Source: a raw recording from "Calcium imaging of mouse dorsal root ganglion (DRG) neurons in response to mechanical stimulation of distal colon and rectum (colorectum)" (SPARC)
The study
The authors keep mouse dorsal root ganglia (DRG) connected to the distal colon and rectum (colorectum) ex vivo, stimulate the colorectum mechanically and then chemically, and record which sensory neurons respond and where they lie.

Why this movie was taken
It is one of many recordings made to map colorectal neurons across ganglia. This is the L6 ganglion of a female mouse, 17.5 weeks, zymosan group (treatment not described in the record). VGLUT2 sensory neurons express the calcium sensor GCaMP6f, brighter when calcium rises. The stimulus, inferred from the file name, is probably graded distension (15 to 60 mmHg); onset times are not recorded. Only a small share of a ganglion's neurons serve the colon. Top: widefield fluorescence, reduced in size. Bottom: same field, aligned, showing each spot's rise over its baseline relative to its surroundings (black none, white 4%), lightly smoothed; it hides field-wide changes, and movement, focus shifts or debris can light it up. Rings or crescents there during shifts are probably dust. 175 frames cover about 35 s, timed from this mouse's other recordings; one frame in 12 was kept, so brief events can be missed. Scale not recorded.

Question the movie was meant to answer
Do any neurons in this ganglion change their calcium signal during the recording, and if so, which, when and for how long?

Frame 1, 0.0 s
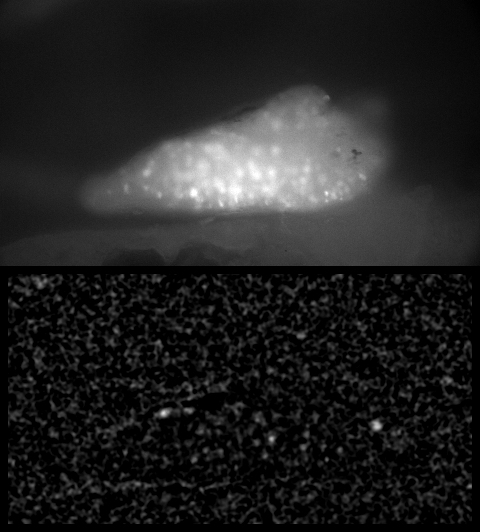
This L6 dorsal root ganglion holds the cell bodies of sensory neurons whose peripheral axons reach the colorectum and other targets, and whose central axons would normally enter the spinal cord. When the gut wall stretches, mechanically gated channels in the endings depolarize them. Spikes then travel to the ganglion and invade the soma, where voltage-gated calcium channels open and GCaMP6f brightens. Calcium rises within a fraction of a second, but clearance and sensor unbinding take longer, so a short burst should leave a longer glow. The probable graded distension would test which few somata serve the colon and at what pressure they are recruited.

For now most of the ganglion looks quiet. Many somata are visible, packed most brightly along one long margin and through the centre, but this steady glow reflects sensor expression, resting calcium and depth, not firing. The rise map is mostly noise, with a compact spot among the central somata that could be a neuron with slightly raised calcium, perhaps spontaneous or already under way. Two brighter spots lie at the ganglion's edge and near the dark specks at its broad end, where slight movement or debris could mimic a rise. One frame cannot separate these, so persistence and decay will be the test.

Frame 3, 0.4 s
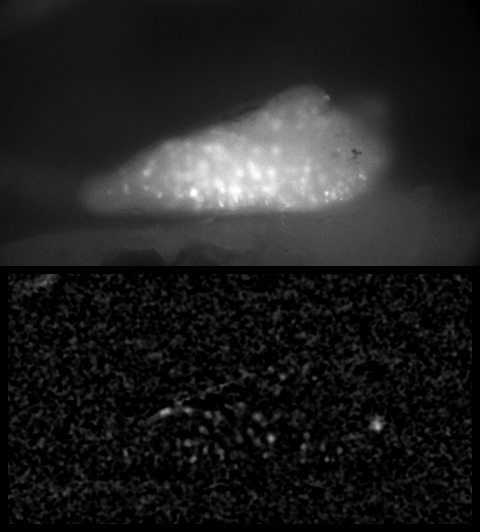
No neuron clearly begins a calcium response over this interval. The raised spot among the central somata holds at about the same level. In 0.4 s that persistence argues against single-frame noise, but GCaMP6f often takes longer than this to fade, so a burst before the recording, slow spontaneous firing or a small steady offset would all look alike.

Many other somata now stand faintly above the background, through the centre and along the crowded margin. Some were already hinted at, and the surrounding noise has dropped, so they are probably being unmasked rather than recruited together. Colonic afferents should be a sparse subset, so a weak rise shared by so many somata fits a slight focus shift or early bleaching of the sensor better than gut-driven spiking. The ganglion's edge lights up as a thin line alongside them, which favours slight tissue movement. The spot near the dark specks also persists, without the rise and decay that would identify a firing neuron.

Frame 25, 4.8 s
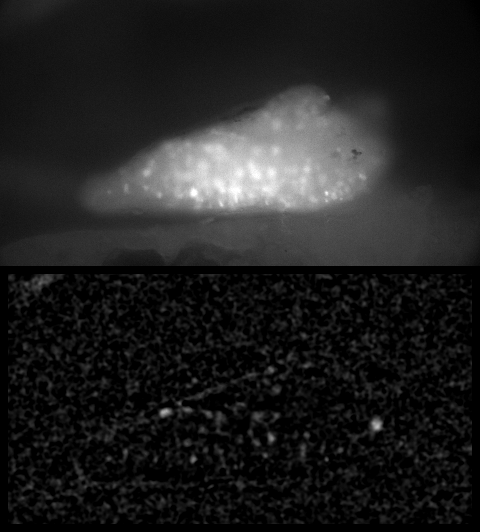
No neuron produces a convincing calcium response over these 4.4 s. The soma-like spot in the centre keeps a small raised signal for most of the interval, but at about 2.6 s it drops into a dark patch while neighbouring tissue lights up beside it, and by 3.4 s it is back near its former level. Calcium clearance could dim a soma, but it would not easily take it below its surroundings and then restore the same level within a second. A small shadow, perhaps debris drifting over the ganglion, is more likely, so the flanking brightening should not be counted as recruitment.

The persistent central offset could still be slow ongoing firing or a slightly raised resting calcium level, but nothing here shows an onset or decay. The edge spot and the one near the dark specks waver without a sustained rise, as does the thin margin line, which still favours small tissue movements. If distension has begun, it has not visibly recruited an afferent here.

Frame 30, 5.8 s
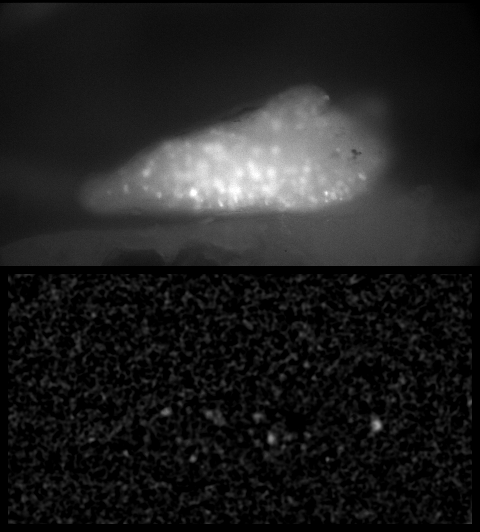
No neuron starts a calcium response over this second, but the ganglion itself moves. The thin line along its margin fades, the edge spot weakens with it, many of the faint somata sink back toward the noise, and lit tissue far outside the ganglion goes dark between 5.4 and 5.8 s. Calcium clearance in a firing afferent would dim that cell on its own, whereas here a tissue border and scattered cells lose signal together. In another distension recording of this ganglion the same outside tissue darkens at the same moment, so the colorectum's first pressure step probably begins here and tugs the ganglion slightly through the attached nerve.

The central soma-like spot stays at about its former level through most of this, so a neuron with slightly raised calcium or slow ongoing firing remains possible. Still, it shows neither onset nor decay, and the spot near the dark specks is just as steady. Persistence alone therefore does not identify a colonic afferent.

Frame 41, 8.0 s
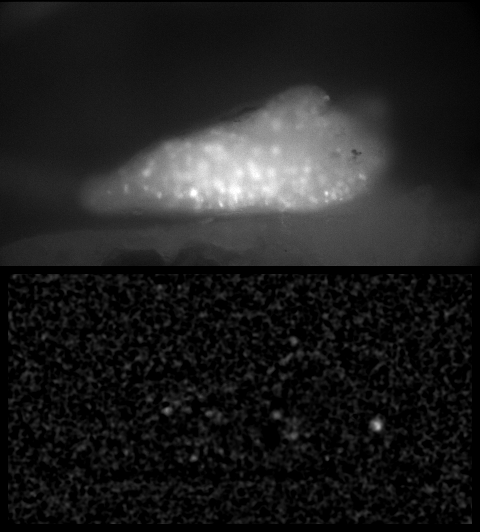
No neuron shows a convincing calcium response over these 2.2 s, and the best candidate is now weaker. The central soma-like spot holds until about 6.2 s, then dims. By 7.6 s its place has become a dark patch, still there at 8.0 s, while tissue just beside it brightens. Calcium clearance could explain the fading, but not easily the drop below its surroundings, which repeats the pattern at about 2.6 s. At 5.8 s a similar dark patch lay next to the bright spot, so a small shadow is probably moving among these somata. Some of the spot's earlier "rise" may therefore have been tissue left uncovered, which makes slow firing less likely than I suggested.

The edge spot and a faint trace of the margin line reappear together by 8.0 s, again favouring tissue movement. The spot near the dark specks dips slightly and recovers, without a clear transient. Any distension so far has not visibly recruited an afferent.

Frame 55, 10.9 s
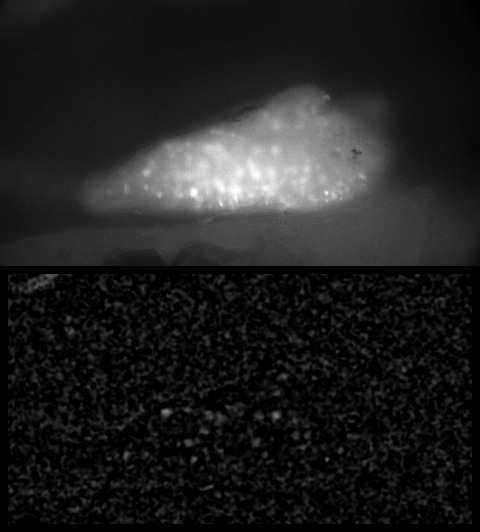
No neuron shows a convincing response over these 2.9 s, but one long-lived candidate switches off. The spot near the dark specks stays bright until about 9.1 s, fades by 9.5 s, and is nearly lost in the noise from 9.9 s onward. A neuron that stops firing could fade this way as pumps and buffers clear its calcium. However, no onset was seen, no distinct soma stands out there in the raw image, and drifting debris could end the signal as easily, so I would not call it an afferent.

The central soma-like spot returns from its dark patch by 9.5 s, then becomes dark again at 10.5 s. Repeated reversal at the same place, below and above its surroundings, fits a passing shadow or local tissue movement better than repeated firing. Tissue outside the ganglion brightens again between 10.3 and 10.7 s, undoing the change at 5.8 s. The ganglion was therefore held slightly displaced for about 5 s, which matches the 5 s pressure steps published for this preparation (PMC6513768); the first step, probably 15 mmHg, seems to have ended without recruiting a visible afferent.

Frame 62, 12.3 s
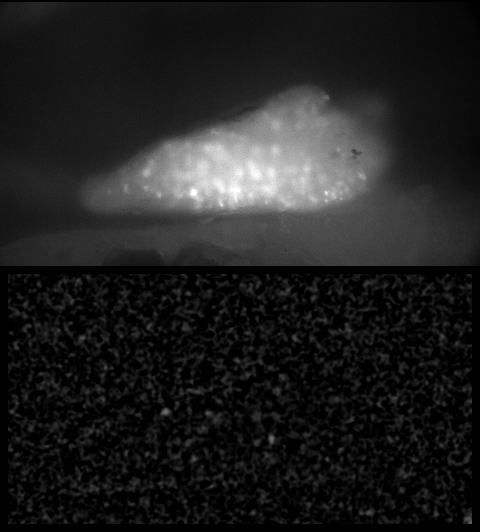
No neuron shows a convincing calcium response over these 1.4 s. The soma-sized spot in the centre emerges at about 11.1 to 11.3 s, stays bright to about 12.1 s and has dimmed by 12.3 s. A short spike burst could produce such a course in GCaMP6f, but this is the same site that has alternately stood above and below its surroundings since the recording began, and it rises no higher now than it did in the first seconds. A neighbouring spot fades as it appears, as expected if a shadow or small local shift covers one soma and uncovers the next.

The clearer event is mechanical. A band lights up beyond the ganglion's narrow end near 11.7 to 11.9 s, where no sensory somata are visible. Between 12.1 and 12.3 s the tissue outside the ganglion goes dark again and most of the small somatic rises sink together. The same change occurs at this moment in another distension recording of this ganglion, so a second pressure step, probably 30 mmHg, is likely starting. The edge spot persists, dimmer, without a distinct transient.

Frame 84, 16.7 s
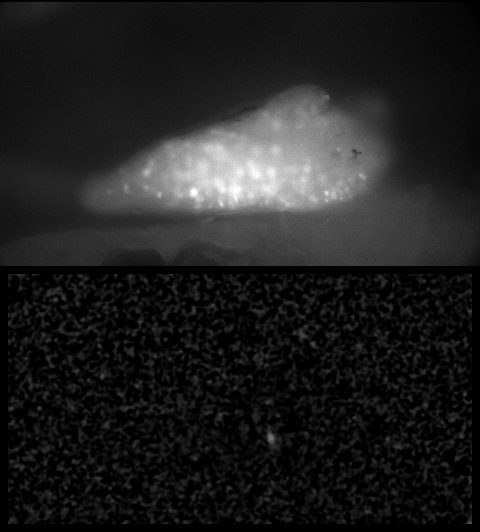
No neuron shows a convincing calcium response over these 4.4 s, although one central site keeps turning on and off. Its weak rise at 12.3 s is gone at 13.1 s, returns faintly at 13.7 s and is clear at 14.5 s, is lost at 15.3 and 15.9 s, then returns by 16.7 s. Short spike bursts could lift a soma like this. But the site also falls about 1% below its usual level between the rises, neighbouring tissue tends to brighten when it darkens, and it did the same before any probable distension step. Calcium can brighten one cell but would not darken it and light its neighbour in exchange, so a small piece of tissue swaying, or a shadow moving across these somata, fits better.

The tissue outside the ganglion stays dark throughout, so the probable second distension step is still being held, and no soma brightens with its onset or stays bright during it. The edge spot fades after 13.1 s and is weak or lost by 14.5 s, with no clear transient. If this step is about 30 mmHg, it has recruited no visible afferent in this focal plane.

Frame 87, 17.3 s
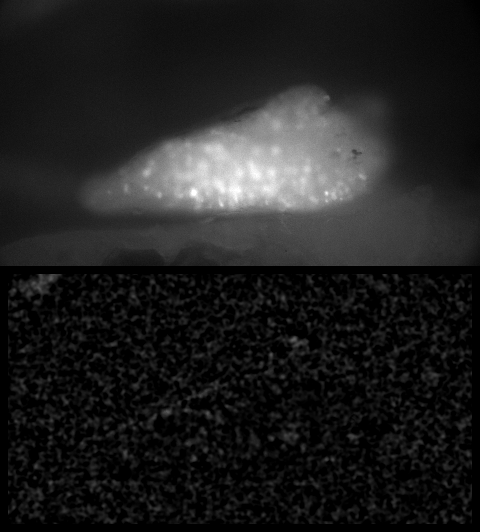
The ganglion shifts as the probable second distension step ends. Its sloping margin faintly lights up again from 17.1 s, with a patch at the edge of its bulge, and tissue well outside it brightens between 16.9 and 17.3 s, where no sensory somata are visible. This comes about 5 s after that tissue went dark, and at the same moment in another distension recording of this ganglion, so it fits pressure being released. The faint spots now seen beside the margin are therefore not good evidence of recruitment.

The central site loses its signal at the same time: its spot stays clear through 17.1 s, then sinks almost into the noise by 17.3 s. After spiking stops, buffers, pumps and sensor unbinding usually dim GCaMP6f in a soma over several tenths of a second or more, so a loss within about 0.2 s is fast for clearance. With its earlier reversals, this favours a local shift or shadow over firing. No sustained distension response is visible.

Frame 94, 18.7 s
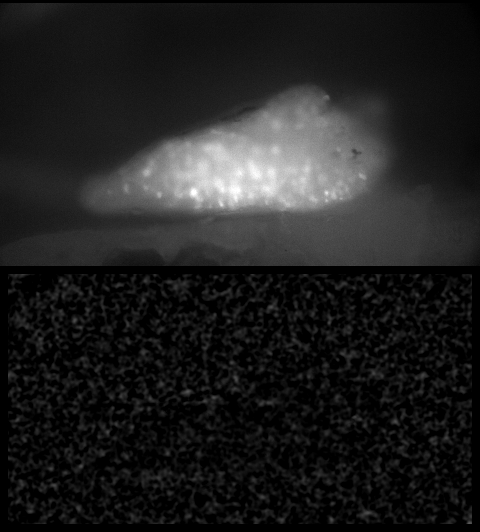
No neuron shows a convincing calcium response over these 1.4 s. The strongest signal is a cluster of spots among the central somata. It stands out at 17.5 to 17.7 s, has mostly faded by 18.1 s, and is followed by a single soma-sized spot in the same region at 18.5 s that is gone by 18.7 s. Brief spike bursts could make such small rises, but the cluster borders a dark patch at the site that keeps reversing, and the lone spot appears as that patch lifts, as expected if a shadow or local shift covers some cells and uncovers others.

The ganglion's sloping margin and the tissue outside it stay lit through 18.3 s, then both fade by 18.7 s, when nearly all the remaining faint somatic spots are lost too and the raw image begins to soften. That shared loss fits the ganglion moving partly out of focus rather than many afferents falling silent together. It comes about 6.4 s after the last such change, as a third pressure step would. A patch on the sloping margin is already beginning to brighten.

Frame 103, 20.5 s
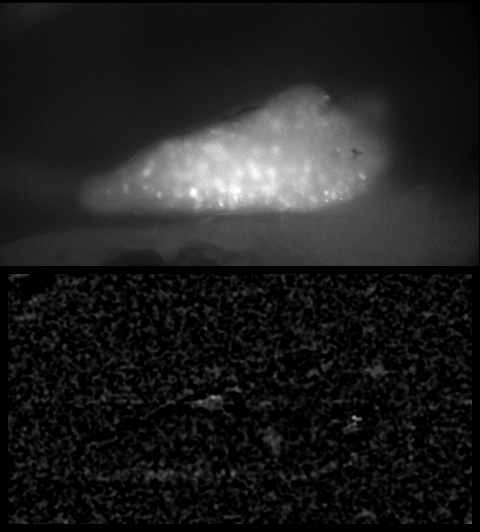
No neuron shows a convincing calcium response over these 1.8 s; the ganglion is being held out of place and slightly out of focus. By 18.9 s a patch on its sloping margin strengthens and the dark specks light up, along with tissue beside the bulge. Faint spots follow along the crowded long margin by 19.3 s, and most of this lasts to 20.5 s. Colonic afferents recruited by distension should appear as separate somata, not as borders and debris brightening together. Other distension recordings of this ganglion lose focus at this same time, so the cause is probably a third pressure step, about 45 mmHg if the published 15, 30, 45 and 60 mmHg sequence was used (PMC6513768), pulling harder on the attached nerve than the first two.

The signal at the specks has their own branched outline, which marks it as debris; it is separate from the spot that faded at the broad end by 9.9 s. A diffuse patch among the central somata appears at 18.9 s, is nearly lost by 19.7 s, then returns from 19.9 s and persists. It lies around the site that has kept reversing, so local movement is likelier than out-of-focus firing.

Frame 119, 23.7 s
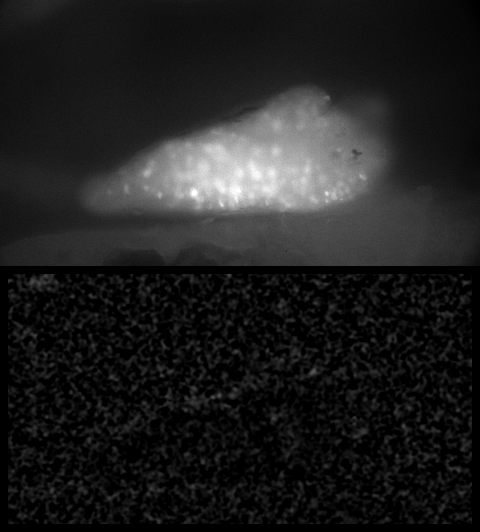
The ganglion is held displaced until about 23.5 s, and one small soma beside a bright cell near the crowded long margin may be recruited meanwhile. Its signal climbs slowly from about 20.5 s to a rise of roughly 1.5% near 22.3 s, while the sloping margin and the specks stay nearly level. It is still faintly raised at 23.7 s. A nociceptive afferent firing a few spikes as a noxious pressure step is held could do this. Light spreading from its bright neighbour, which dims slightly with the loss of focus, could contribute, so this is only a weak candidate.

The sloping-margin patch, the specks and most faint long-margin spots sink together between 23.3 and 23.7 s, when the raw image sharpens, the tissue outside the ganglion relights and the blank strip along the frame's border disappears. Calcium clearance would dim each soma at its own rate and could not switch off debris and a tissue border in the same step. The hold lasted about 5 s, like the two before it, and fits a third pressure step being released. The diffuse central patch is gone by 21.1 s, then returns weakly near 22.3 and 23.3 s, again like the reversing site and not like a sustained response.

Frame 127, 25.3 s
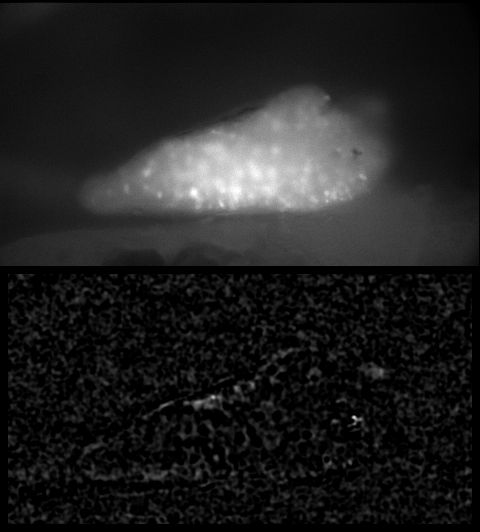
No neuron shows a convincing calcium response over these 1.6 s, the pause between two holds of the ganglion. At 23.9 s a small crescent lights up among the central somata, fades through 24.3 s and is nearly gone by 24.5 s. Calcium clearance after a short burst could follow that course, but a dark patch appears beside the crescent and fades with it, so a passing shadow or local movement is likelier than spiking. The small soma near the long margin loses its faint signal over about a second.

By 25.3 s, within about 0.2 to 0.4 s, the ganglion shifts abruptly, mostly in depth. The raw image softens along the crowded long margin, and many somata there and in the centre become dark discs with faintly raised rims. Light spreading from defocused cell bodies would do this, whereas firing would brighten the somata themselves. The sloping margin and the specks light up in the same step, again as edges and debris. Other distension recordings of this ganglion lose focus at this moment too, so this is probably the fourth and strongest pressure step. A real response starting now could be masked.

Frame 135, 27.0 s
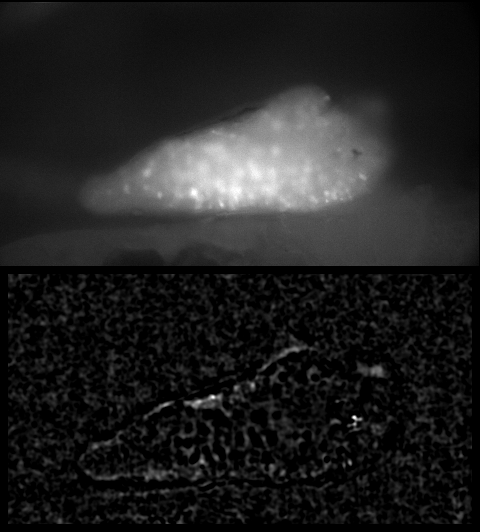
Two small somata near the crowded long margin begin to brighten while the ganglion is held displaced, the best evidence so far that distension recruits afferents here. One, beside a bright cell, climbs from about 1% above its baseline at 26.2 s to nearly 3% by 27.0 s; it is the cell that rose weakly around 22.3 s. The other, farther toward the broad end, shows nothing until 26.8 s, then starts to rise at 27.0 s. Neither rise coincides with the abrupt shift at 25.3 s, as a pure movement signal should. Gut stretch held at a noxious pressure, opening mechanically gated channels until spikes reach the soma, would give this delayed onset, though the first cell may also catch light from its neighbour.

The sloping margin, the specks and the patch beside the bulge remain lit, and the outline also runs around the narrow end; dark discs with raised rims persist among the central somata. All this is held defocus. A diffuse, ring-like patch among the central somata is faint at 25.5 s, clear from 25.9 to 26.4 s and nearly gone by 27.0 s. It surrounds the site that keeps reversing, so dust or local movement is likelier than a burst.

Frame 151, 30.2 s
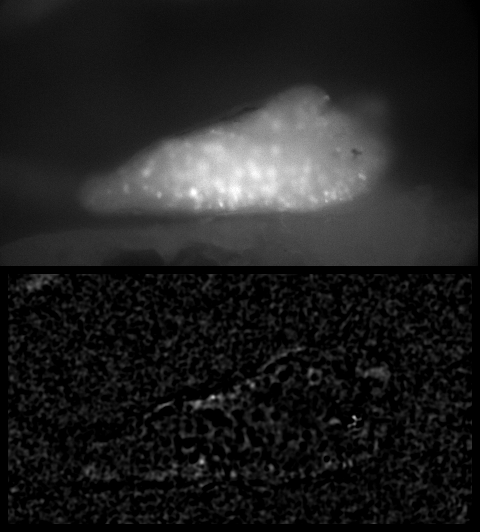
Two small somata near the crowded long margin are probably firing while the ganglion is held displaced. The one farther toward the broad end jumps to about 2.5% above its baseline by 27.2 s, within about 0.4 s, then sags slowly but stays lit. The margin, specks and soma rims around it hold nearly steady, so a shift does not explain this onset, whereas calcium entering with a spike burst would. The same soma brightens by about 5% during flow along the gut lining in another recording of this ganglion, which makes a mechanosensitive colorectal afferent the likeliest identity. The other, beside one of the ganglion's brightest somata, reaches 3 to 4% near 28.0 s and holds about 3%. Light displaced from its defocused neighbour could supply part of that signal.

The outline, raised rims, sloping margin and branched specks stay lit through 30.0 s, then weaken together at 30.2 s as tissue far outside the ganglion relights. The hold lasted about 5 s and fits the last pressure step, probably 60 mmHg, being released. The two somata remain lit. The spot beyond the specks at the broad end also brightens, from about 26.5 s to a peak near 28.3 s, then fades before the release; no soma is visible there, so it stays unexplained.

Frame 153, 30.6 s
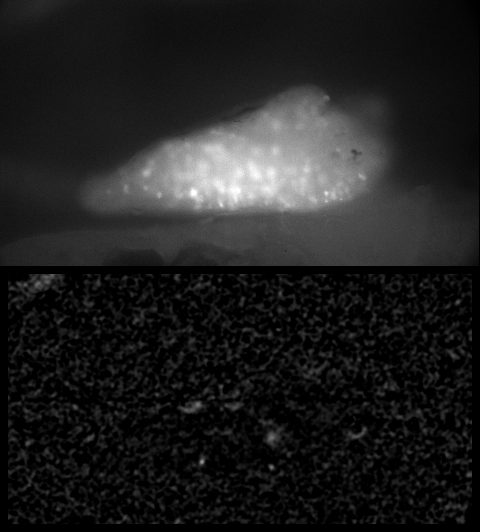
The two small somata near the long margin stay bright as the ganglion settles back, which separates them from the movement. The raised rims, margin outline and branched specks nearly vanish by 30.6 s and the raw image sharpens, yet both cells keep about 2 to 2.5% of extra signal. The bright neighbour of one has already regained its usual brightness, so displaced light no longer explains that cell. Calcium left by a spike burst would outlast the stimulus in this way, because pumps, buffers and sensor unbinding take about a second or more.

A diffuse patch with a brighter core appears among the central somata at 30.4 s and strengthens by 30.6 s. Calcium entering a neuron could rise this fast, but it lies at the site that has reversed throughout the recording and emerges just as the ganglion refocuses, so local movement is likelier. The new crescents by the specks and near the sloping margin look like dust.

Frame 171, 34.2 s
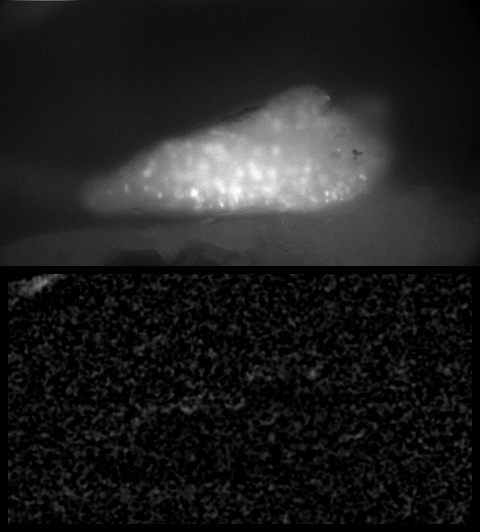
The two small somata near the long margin dim gradually, as neurons clearing calcium should. The ganglion is nearly back in place by about 31 s, but both cells still hold about 2% above baseline at 31.2 s, fall to about 1% by 32.4 s and then fade toward the noise with little trace by 34 s. Fading over 2 to 3 s, after borders and debris have already gone dark, fits calcium clearance after spiking stops; in the same kind of preparation, GCaMP6f in these somata usually returns to baseline within 1 to 2 s (PMC6513768). Their shared decline fits two afferents silenced together by release of the pressure, although their onsets differed.

The central patch is lost by 31.2 s, a smaller spot flashes there at 33.0 s and is gone by 33.6 s. This on-off pattern again suits a shadow or local movement better than a firing soma. Faint crescents that persist among the central somata are probably dust. One faint spot in the bulge remains at a similar low level; its slow rise, with no clear onset or decay, is not identifiable as firing.

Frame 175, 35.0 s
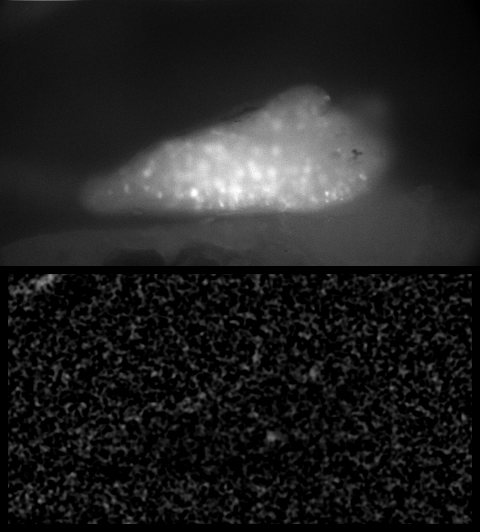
No new neuron shows a convincing response over this last 0.8 s. The spot among the central somata is barely visible at 34.2 s, clear by 34.4 s, strongest at 34.6 to 34.8 s, and dimmer and more diffuse at 35.0 s. A short spike burst could produce this, but it is the same site that has stood alternately above and below its surroundings since the start, before, during and after the probable distension steps. The same site flickers in other recordings of this ganglion, including one made during mucosal flow, and its neighbours usually brighten as it darkens. A small piece of tissue or debris that stays with the ganglion and sways over the somata therefore explains it better than firing. The last frame is also noisier, so the dimming is uncertain.

The bulge spot remains at a similar low level throughout; without a clear onset or decay, it is still not identifiable as firing. The two small somata near the long margin are now close to baseline, so the ganglion ends quiet about 5 s after the last step appears to have been released.

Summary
This L6 ganglion holds VGLUT2 sensory neuron somata, a few of which should serve the colorectum. Gut stretch would depolarize their endings. Spikes would then invade the soma, calcium would enter, and GCaMP6f would brighten within tenths of a second and fade more slowly.

The ganglion was displaced four times, at about 5.8 to 10.7, 12.3 to 17.2, 18.7 to 23.5 and 25.3 to 30.2 s. The first two shifts were slight, the last two larger and with increasing loss of focus. Tissue borders, debris and soma rims lit up together in these, which calcium cannot explain. The timing matches the published 5 s steps of 15, 30, 45 and 60 mmHg (PMC6513768), so these are probably the distension steps.

During the fourth hold two small somata near the long margin brightened. One climbed from about 26.2 s to 3 to 4% near 28.0 s, after a weaker rise near 22.3 s. The other rose within about 0.4 s at 27.0 s to about 2.5%. Both outlasted the ganglion's return and faded over 2 to 3 s. Most other somata kept their steady resting glow.

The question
Probably yes: two neurons, from about 26 to 27 s until roughly 33 s. The cell that starts at 27.0 s is the stronger case, because it rises while the tissue is held still, decays after the tissue has settled, and brightens by about 5% during mucosal flow in another recording of this ganglion. The other sits beside a very bright soma, so displaced light may add to its rise, but not to its slow decay. If the steps are in the published order, both respond mainly at 60 mmHg, the first perhaps also weakly at 45 mmHg.

The central spot that flickers from 0 to 35 s is not a good candidate: it falls below its surroundings as often as it rises, neighbours brighten as it darkens, and it does the same in other recordings, including one with mucosal flow. The spot at the broad end, bright until about 9 s and again near 28 s, stays unexplained. Pressure was not recorded, and defocus and frame skipping could hide further weak or brief responses.

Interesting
1. The ganglion moves with each probable step, more at later ones, and other distension recordings of it move at the same times. Pull through the attached nerve is likely. I am confident of the timing, less of the pressures. Recording pressure with the images would test it, and fixing the nerve should remove the movement while leaving true responses.

2. The cell starting at 27.0 s responded late in the strongest step and also to mucosal flow. Published muscular-mucosal afferents respond at all four pressures, so this cell may sit outside that class, or its earlier spikes were missed. Full-rate imaging of repeated steps in one focal plane would tell.

3. The central flicker moves with the ganglion and trades brightness with its neighbours, so loose tissue or debris attached there is likelier than spontaneous firing. A calcium-independent reference channel, then lidocaine, would separate them.

